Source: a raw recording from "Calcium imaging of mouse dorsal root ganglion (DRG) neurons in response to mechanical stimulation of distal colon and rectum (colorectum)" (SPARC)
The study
The authors image whole dorsal root ganglia (DRG), kept alive ex vivo and still connected to the mouse colorectum, to characterise how colorectal sensory neurons respond to mechanical and chemical stimuli and where those neurons lie.

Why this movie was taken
It is one of many routine recordings, not chosen for what it shows. It films an L6 ganglion (female, 17.5 weeks, zymosan group). VGLUT2 neurons express the calcium sensor GCaMP6f (brighter when calcium rises); only a small share serve the colon. Judging by the file name, the stimulus is probably graded colorectal distension (15 to 60 mmHg); onset times are not recorded. Top: widefield fluorescence, reduced in size. Bottom: the same field after alignment, showing rise over baseline relative to surroundings (black none, white 5%), lightly smoothed; it hides field-wide changes, and movement, focus shifts or debris can light it up. Rings or crescents there when tissue shifts are probably dust. The 175 frames (one in 12 of 2100) span about 35 s, timed from this mouse's other recordings; brief events can be missed. Scale unknown.

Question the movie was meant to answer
Do any neurons in this ganglion change fluorescence during the recording, and if so, which, when and how?

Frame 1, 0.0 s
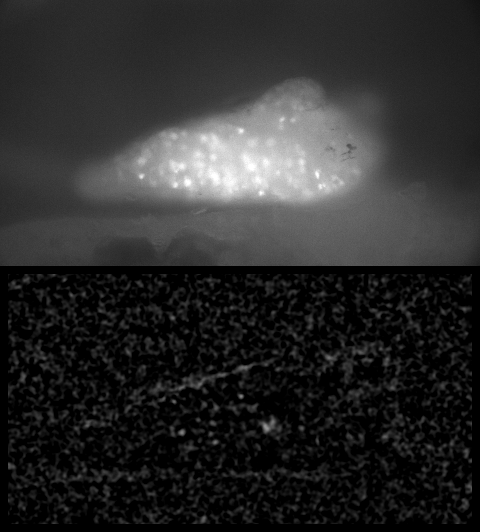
This L6 dorsal root ganglion holds the cell bodies of pseudounipolar sensory neurons, each sending one axon branch to the periphery and one to the spinal cord. A small share of them innervate the distal colon and rectum, in mice largely through the pelvic nerve. When the gut wall stretches, mechanically gated channels in their endings should depolarise them. Spikes that invade the soma then open voltage-gated calcium channels, and GCaMP6f brightens within a fraction of a second and fades more slowly as calcium is cleared. Distension, if that is the stimulus, would therefore pick out a few colonic afferents among many silent neighbours; zymosan is used elsewhere to inflame the colon and sensitise such afferents.

For now the ganglion looks mostly at rest. Many VGLUT2 somata glow steadily through its body, but their unequal brightness probably reflects sensor expression and depth as much as calcium, so a bright cell is not necessarily a firing one. The rise map shows one weak patch mid-ganglion and a few faint spots, some over bright somata. These could be slight calcium elevation, but early bleaching or movement would look similar, and the line along the ganglion's upper margin does suggest a small tissue shift. No neuron can yet be called responsive.

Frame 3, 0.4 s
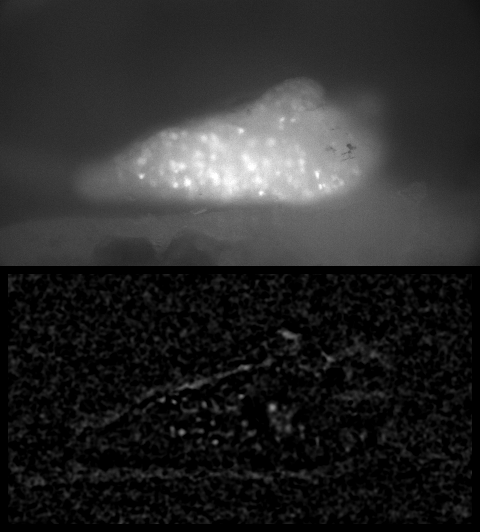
The mid-ganglion signals are probably something moving over the tissue, not a neuron starting to fire. A compact, soma-sized rise appears by 0.4 s just above the earlier patch, as fast as GCaMP6f would answer a spike burst. But the earlier patch vanishes at exactly the same time, and a short band lights up just outside the upper lobe, where there are no cell bodies. Calcium in one VGLUT2 neuron would not darken its neighbour and brighten the lobe's edge together, whereas a loose strand or membrane swaying over the ganglion could shade and uncover all three places at once.

The small spots over other bright somata hold steady while the ganglion's upper margin lights up further, so slight tissue movement probably explains most of them. Most neurons still look quiet, and nothing yet shows a gut-driven response.

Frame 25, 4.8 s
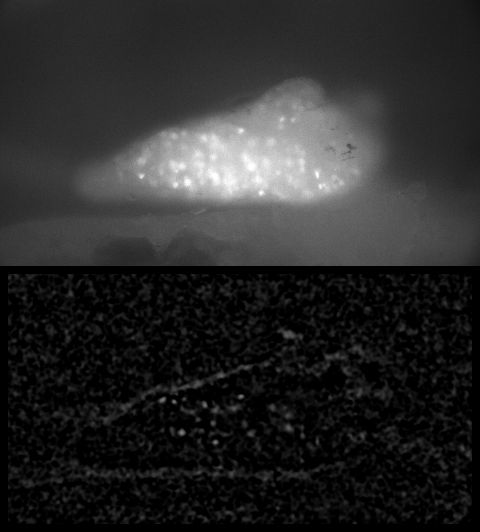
One neuron near the lower edge of the ganglion, toward its blunter end, gives the most convincing calcium transient so far. A compact rise, as wide as a single soma, begins at about 0.5 s, stays near its peak from about 1 to 2.6 s without shifting, halves by 3.0 s and leaves only a weak tail by 4.4 s. About two seconds of repeated spiking would hold somatic calcium up like this, and the fall after it stops fits clearance. The tissue around it brightens by only a fraction as much, and the ganglion stays still and in focus, which argues against movement; a settling speck is not fully excluded. Nothing links the firing to a gut stimulus, so it may be spontaneous.

Mid-ganglion, the spot flagged at 0.4 s weakens as the first patch returns, and that patch is almost gone again by 4.8 s, when the band beside the upper lobe relights. This exchange between places supports swaying material rather than repeated firing. The steady spots over other VGLUT2 somata persist without new rises, so no broad recruitment is visible.

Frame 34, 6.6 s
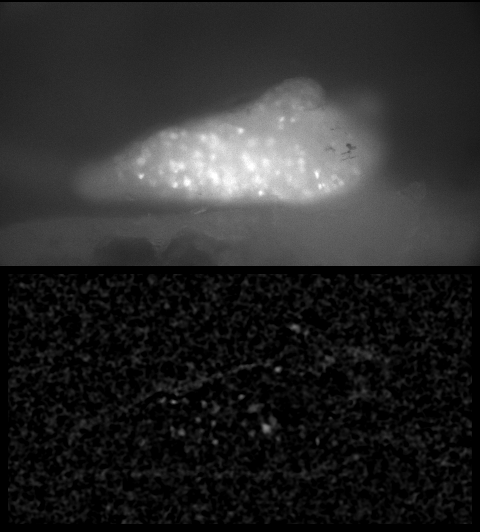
The ganglion shifts slightly between 5.8 and 6.2 s and then holds its new position, by roughly a third of a bright soma's width. Its margins dim as it does so, while the VGLUT2 somata stay in focus, so this is a small sideways displacement. A pull through the attached nerve when the gut is distended could do this; in this laboratory's published protocol each pressure step lasts 5 s (PMC6513768), but the cause cannot be seen here.

No neuron clearly answers the shift. The mid-ganglion patch brightens from 5.0 to 5.8 s and holds to 6.6 s, which might suggest firing, but it was already recovering before the ganglion moved and had faded and returned in the same place earlier. The small spot at the base of the upper lobe strengthens with it, as it did at 3.8 to 4.4 s. Two places that repeatedly brighten together, while the band beside the lobe dims, fit swaying material better than two neurons. The steady spots elsewhere do not increase.

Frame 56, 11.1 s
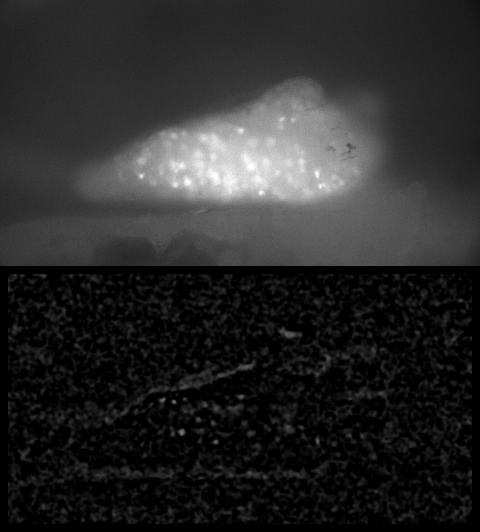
The ganglion stays slightly displaced until 10.5 s, then returns by 10.7 s, and its upper margin and lobe light up again as bands. The hold lasts nearly 5 s. That length matches one pressure step in this laboratory's distension protocol (PMC6513768), so a gut stimulus is a plausible cause. No VGLUT2 neuron brightens for the duration and fades with the return, as a stretch-driven afferent would.

The mid-ganglion patch outlasts much of the hold but does not follow it. It dips around 7.6 s, recovers, and has vanished by 10.1 s, before the ganglion returns, just as a compact spot appears a short distance away and the band beside the upper lobe brightens. The spot at the base of the upper lobe fades by 7.6 s and comes back at 8.2 to 8.7 s. These exchanges again fit material swaying over the surface better than firing. A spot toward the tapered end shows only at 8.9 s, too little to call a response.

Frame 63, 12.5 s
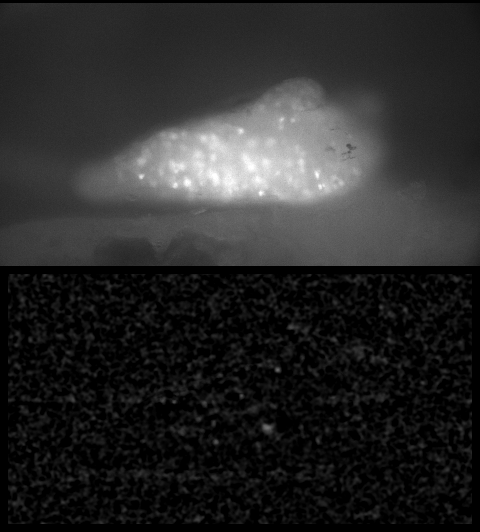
The ganglion shifts again at 12.3 s, by about as much as at 6 s, after some 1.6 s at rest. The bands along its margins and the small spots over scattered VGLUT2 somata fade together within 0.4 s, which independent neurons clearing calcium would hardly do. The same size of shift, starting just over 6 s after the first, suggests a timed, repeated pull such as a second distension step, though no pressure record confirms it. No neuron brightens with this onset.

Mid-ganglion, the compact spot lit from 11.3 to 12.1 s gives way at 12.3 s to the patch seen earlier, while the band beside the upper lobe fades and the small spot at its base strengthens. GCaMP6f could rise that fast in a firing soma, but the same places have swapped in this way before, so swaying material remains the better explanation.

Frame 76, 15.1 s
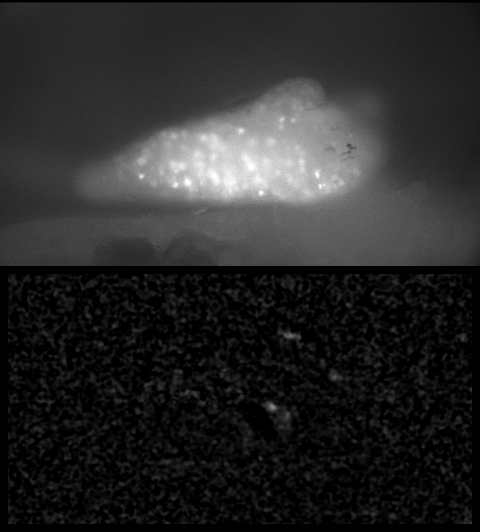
The ganglion stays in its second displaced position with no clear neuronal response to the shift. Mid-ganglion, the patch lasts to 13.3 s, is lost by 13.7 s and briefly returns near 14.2 s. At 15.1 s a compact rise with a diffuse tail appears a short way off, beside an elongated area that has darkened and is larger than a single soma. A spike-driven calcium rise would brighten one VGLUT2 cell, not dim a strip of tissue beside it. The short band at the upper lobe, lit from 13.5 s, lies just outside the tissue and brightens as the patch fades, so the same swaying material probably causes both.

A small signal at the shoulder between the lobe and blunt end emerges at about 14.5 s and is clearer at 15.1 s. It starts some 2 s after the ganglion shifted, later than GCaMP6f would report a neuron that fired at the onset. It could be a neuron responding late, but it needs to persist. The other neurons show no clear response.

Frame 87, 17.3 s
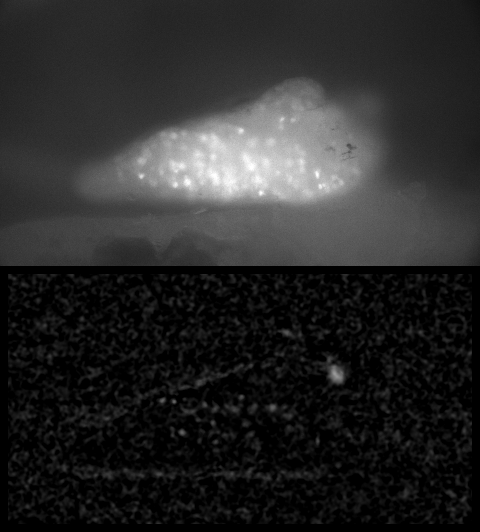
The shoulder between the upper lobe and the blunt end brightens steadily and becomes the strongest signal in the ganglion by 17 s, but it behaves unlike a typical firing neuron. It builds smoothly over about 3 s to roughly 5% above its earlier level, whereas GCaMP6f elsewhere rises within 0.2 s of a spike (PMC6709205) and this laboratory counted transients that rose 3% within 0.2 s (PMC6513768). Accumulating calcium during prolonged firing could be that slow. However, the signal is two to three times as wide as a bright soma, and no distinct cell stands out. A deeper, blurred neuron is possible; so is a fold of tissue or shading material moving slowly at this notch.

At 17.1 s the ganglion returns from its second displacement, again nearly 5 s long, and both margins and many spots over somata light up together. The shoulder does not fall with this return, so it is not simply tracking the pull or a stimulus that caused it. Mid-ganglion, the dark strip clears, a spot appears at 16.1 to 16.5 s and a dark patch returns, again suggesting swaying material.

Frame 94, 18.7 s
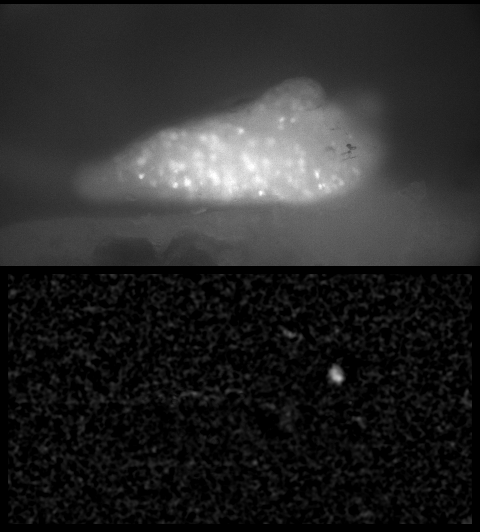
The ganglion rests from 17.1 to 18.5 s, then shifts a third time at 18.7 s, farther than before. Both long margins and the spots over scattered somata stay lit through the rest and almost vanish together with the shift, which fits displacement and not recruitment. Shifts starting near 6, 12.3 and 18.7 s now form a regular series, as a stepped distension might produce, although that is inferred from movement alone.

The shoulder signal grows slightly and becomes more compact by 18.7 s, about 4 s after it emerged. A stretch-driven VGLUT2 neuron should have begun clearing calcium while the ganglion was at rest, yet no fall appears. If this is a neuron, it must keep firing between the pulls. A fold of tissue or shading material is at least as likely, because no sharp soma is visible there.

The short band beside the upper lobe persists, and a faint mid-ganglion patch returns beside a dark area, neither convincingly neuronal.

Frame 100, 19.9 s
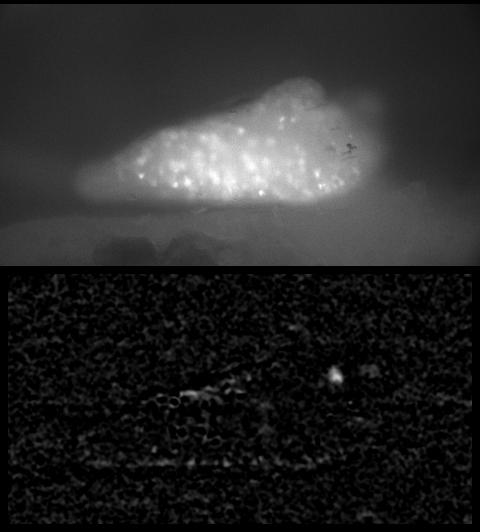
The ganglion is held in its third displaced position, now roughly half a bright soma's width from rest and slightly out of focus. Both long margins brighten together from 18.9 s, and soma-sized dark centres with bright rims appear over several cell bodies. Rising calcium should brighten a soma's interior, so these rings show defocus and not firing. If the shifts follow gut distension, the growing movement would fit rising pressure, but it also hides small responses in these neurons.

The shoulder signal stays in place and compact, little changed by 19.9 s and about 5 s after it emerged. Continued firing might be balancing calcium clearance, but the signal shows no onset response to this shift. A faint, diffuse patch grows beside it, over blurred tissue at the blunt end's edge. A deeper neuron is possible there, but its growth with the margins makes defocus likelier. No other neuron is convincingly recruited.

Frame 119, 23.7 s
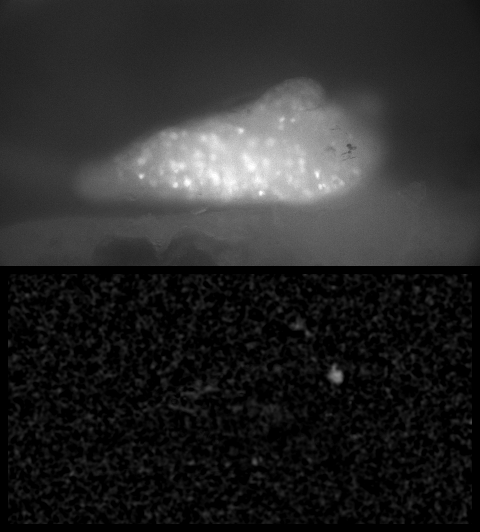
The ganglion's third displacement ends at 23.7 s after nearly 5 s, with no neuron clearly recruited. The lit margins and ring-shaped signals over somata persist to 23.5 s, then almost vanish together as the cell bodies sharpen. One mechanical return explains this better than many neurons clearing calcium at once.

The shoulder signal is still present about 9 s after it emerged, but it is not independent of the movement. It weakens as the ganglion returns, while the faint patch beside it disappears at the same moment. Part of its brightness was therefore probably defocus. Calcium falling when a stimulus ends could look alike, but the neighbouring patch, over blurred tissue at the edge, behaves the same way without looking like a cell. What remains is a raised level that still has no visible soma.

A weak spot near the upper lobe appears to lie just outside the tissue, making swaying or drifting material likelier than a neuron.

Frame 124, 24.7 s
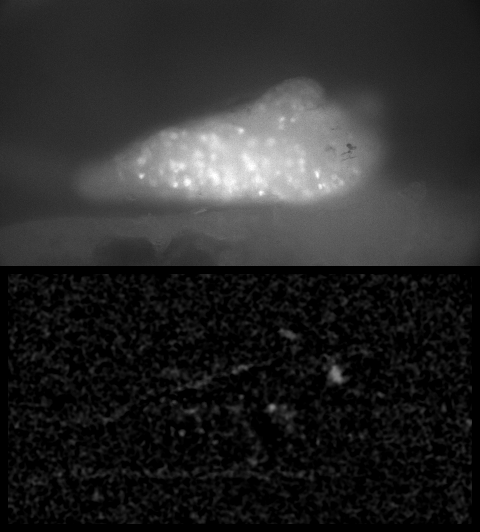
The ganglion is back near its resting position and focus, and both margins light up again from 23.9 s. The shoulder signal settles at a lower, steady level, about 10 s after it emerged. Its first part is therefore a lasting change at this spot, separate from the part that came with the displacement. A neuron firing evenly could maintain it, but GCaMP6f would be expected to fall and recover as firing varied, and no such change is seen. A fixed fold or slowly shifted material fits equally well.

Mid-ganglion again offers no secure neuron. A small spot at 23.9 to 24.1 s gives way by 24.5 s to a compact rise a short distance away, beside a darkened area, just as the band beside the upper lobe brightens. That is the same exchange seen repeatedly since the start, and it ties these signals to material swaying over the tissue. No VGLUT2 neuron brightens as the ganglion comes to rest.

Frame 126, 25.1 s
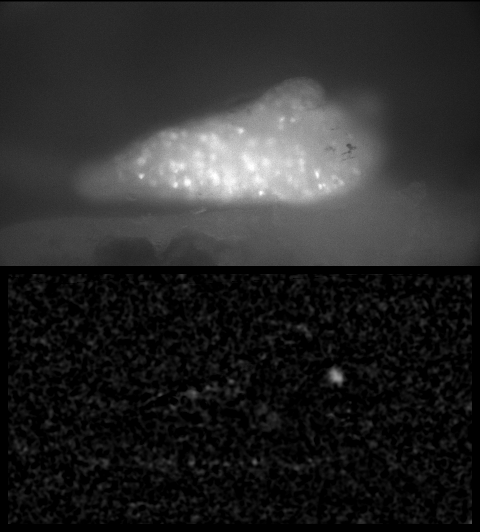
The ganglion begins to shift once more at 25.1 s, and most of the line along both margins fades. This is about 1.4 s after the last return, the same short rest that separated the earlier shifts. The shoulder signal stays in place and looks rounder and slightly stronger as the movement starts, so its outline and brightness still depend partly on position and focus. A steadily firing VGLUT2 neuron may lie beneath, but a fixed fold or shifted material remains possible.

The mid-ganglion spot flagged at 24.5 s is almost lost by 25.1 s as the dark area beside it fills in, leaving only a faint diffuse patch. Calcium clearance in one cell would not restore light to its neighbours, so this is more of the swaying already seen. Tiny spots near the lower margin at 25.1 s are too brief to call firing, and no other neuron is clearly recruited.

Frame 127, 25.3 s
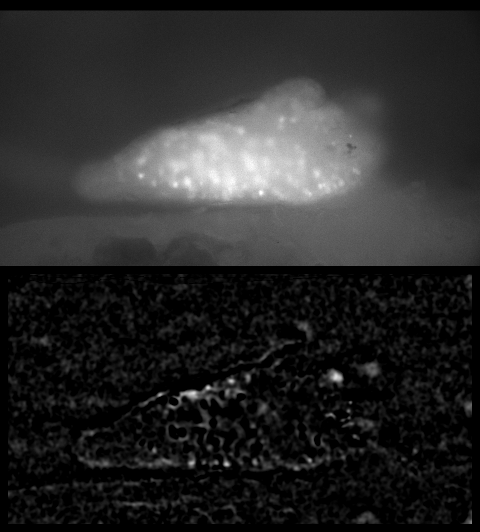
The whole ganglion has shifted and moved through focus within 0.2 s, by more than the width of a bright soma and the farthest so far, rather than many VGLUT2 neurons firing together. Mid-ganglion somata blur and darken at their centres while their surroundings brighten, the reverse of what calcium entry into a soma would produce. Both long margins light up at the same moment, along with spots near them, including those flagged at the lower margin at 25.1 s. It is the fourth shift in a series beginning near 6, 12.3, 18.7 and 25.1 s. This laboratory's protocol uses four distension steps, 15 to 60 mmHg (PMC6513768), so a pull from the gut at the highest pressure is the likeliest cause, though no pressure trace confirms it.

The shoulder signal brightens sharply with the jolt, and the patch beside it returns at the same time. An added burst of firing in a high-threshold neuron could do that, but the shared timing with defocused tissue makes the increase probably mechanical.

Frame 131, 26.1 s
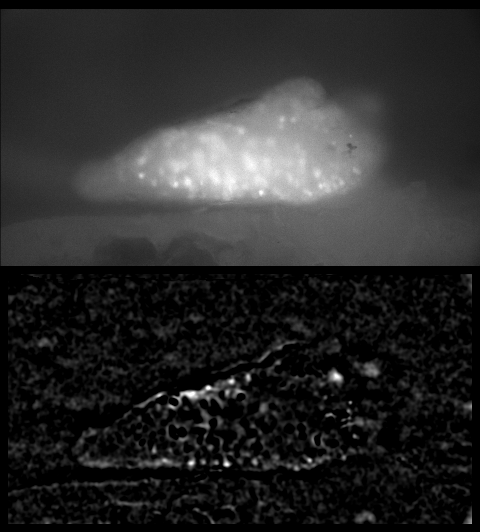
The ganglion has settled into its new position and focal depth after the jolt at 25.3 s and is staying there. VGLUT2 somata in mid-ganglion keep their dark centres and bright surrounds, and both margins and the soma-sized spots along them stay lit and fixed to 26.1 s. If one spike burst had fired these cells together, GCaMP6f should be visibly fading by now, and the dark interiors would remain unexplained; a held displacement accounts for both. If gut distension is doing the pulling, responses to the strongest step would be hidden within this pattern. Only the tip of the upper lobe changes much, its edge signal strengthening to 25.7 s and then fading, probably a small local shift.

The shoulder signal holds the extra brightness it gained with the jolt, and the patch beside it does the same. Calcium entry could stay high during a maintained stretch, but two neighbouring places gaining together and holding together fit defocus better.

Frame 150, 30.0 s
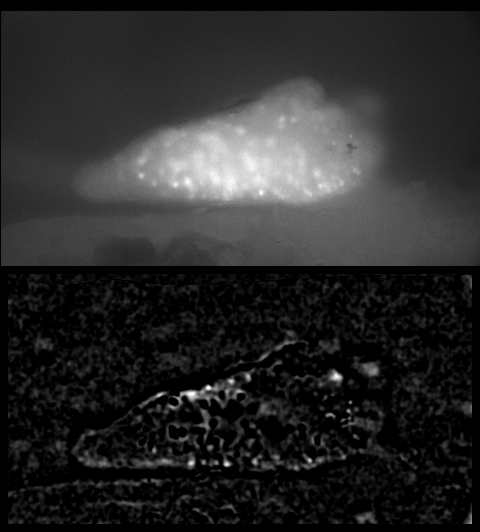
The ganglion is still held in its displaced position, with no sign that more neurons are being recruited. Dark-centred VGLUT2 somata, both lit margins and the soma-sized spots along them keep the same pattern to 30.0 s, almost 5 s after the jolt. Calcium in separate neurons would be expected to rise and clear at different rates, so this frozen pattern strengthens the case for displacement. The hold now has about the length of one pressure step in the published protocol (PMC6513768).

The shoulder signal keeps its raised level, perhaps slightly weaker by 30.0 s and now about 15 s after it first emerged. Sustained firing could maintain it, but so smooth a plateau, with no bursts or adaptation, also fits a fold or defocused material. The patch beside it is just as steady, so steadiness alone does not identify a neuron.

Mid-ganglion, the area that has been dim since the jolt darkens further by 30.0 s over more than one soma, with a diffuse patch beside it, again unlike a single neuron firing.

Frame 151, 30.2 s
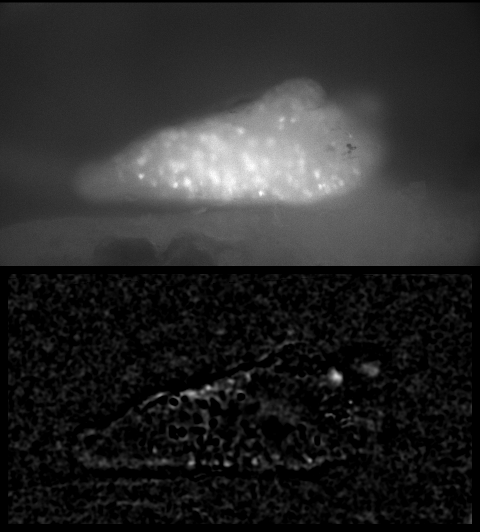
The ganglion is moving back from its displaced position, and this is not many neurons clearing calcium at once. Within 0.2 s the signals along both margins, the soma-sized spots on them and the bright surrounds of dark-centred VGLUT2 somata all weaken together. GCaMP6f fades at different rates in independent neurons, and calcium clearance would not dim an edge, so one mechanical change explains them better. The return is incomplete, because the same pattern remains faintly.

The shoulder signal weakens with this return, losing a small part of its brightness and becoming broader and rounder, while its place does not change. The patch beside it is also dimmer, though it lags the margins. A fall in firing when a stimulus ends is possible, but the simultaneous refocusing explains the loss without it. Mid-ganglion, the dark area persists while its diffuse patch fades, and no new neuron is recruited.

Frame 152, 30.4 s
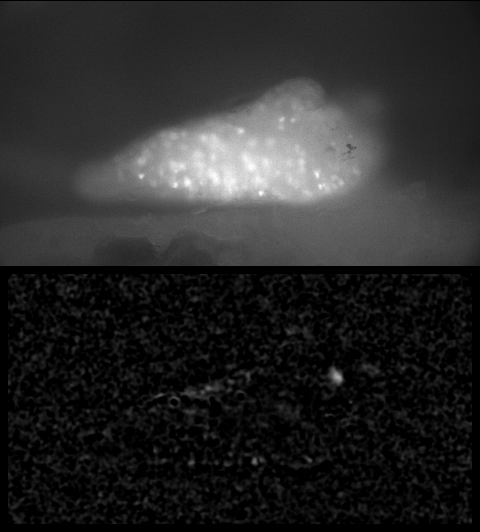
The ganglion has now moved most of the way back to its earlier position and focus, completing within about 0.4 s a return as abrupt as the jolt at 25.3 s. VGLUT2 somata in mid-ganglion look sharper and nearly all lose their dark centres and bright surrounds, while both margins fade to remnants. Because these signals collapse together, too uniformly for independent neurons clearing calcium, the 5 s pattern was almost certainly displacement. A few spots along the lower margin remain weakly, probably residual offset, though one or two slow responders cannot be excluded.

The patch beside the shoulder fades almost completely, which ties it to the movement. The large dark area in mid-ganglion disappears too, so in that episode defocus probably contributed.

The shoulder signal falls further with the return but stays clearly visible and in place. Only its underlying rise, present before the jolt, survives; the increase gained during the displacement is being lost. Sustained calcium entry could explain the remainder, and a fold or shifted material could as well.

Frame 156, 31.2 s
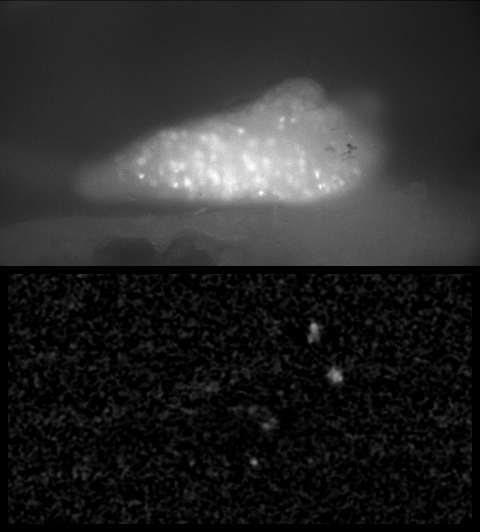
The ganglion has finished settling, and no clear recruitment of VGLUT2 neurons follows. The last of the upper margin's line and most lower-margin spots fade by 31.0 s. One lower-margin spot outlasts them, narrowing from a pair to a single point near a very bright soma. That cell could be clearing calcium slowly, but even a slight offset beside so bright a soma would leave the same trace.

The shoulder signal is back at the level it had at rest before the jolt, about 16 s after it emerged. Its recent loss therefore reflects the return to focus and gives no evidence that firing is slowing; the underlying change persists.

A new, strong signal at the upper lobe's tip at 31.2 s is probably not a neuron: it appears to lie just outside the tissue, and a weaker spot lay on the tip's other side at 30.6 to 30.8 s, so swaying or drifting material fits better. Mid-ganglion, a patch vanishes at 31.0 s and reappears beside a dark area, again more like moving material.

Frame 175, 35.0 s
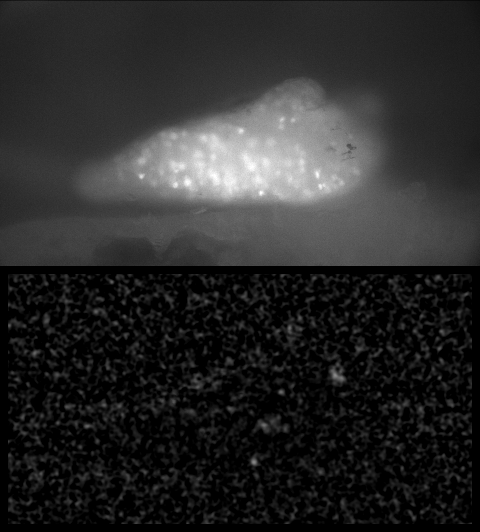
The recording ends with the ganglion at rest, a lasting change at the shoulder and no clear recruitment of other neurons. No further shift has come since 30.6 s, so the series stopped after four. The shoulder signal keeps its place about 20 s after it emerged and nearly 5 s after the last return, only slightly weaker by 35.0 s. A distension-driven VGLUT2 neuron should have cleared most of its calcium by now. Firing that continues without a stimulus would explain the signal, but so would a fold or shifted material, and no distinct soma or clear recovery settles it.

The lower-margin spot stays just as small and steady. GCaMP6f should have faded noticeably in nearly 4 s if that cell were only clearing calcium, so a slight residual offset beside the very bright soma is now likelier, although continued firing remains possible.

The upper lobe's signal fades by 33.0 s, returns displaced and curved at 33.8 s, and is almost gone by 35.0 s, as swaying or drifting material would. The mid-ganglion patch persists beside its dark area, still a poor match for a single firing neuron.

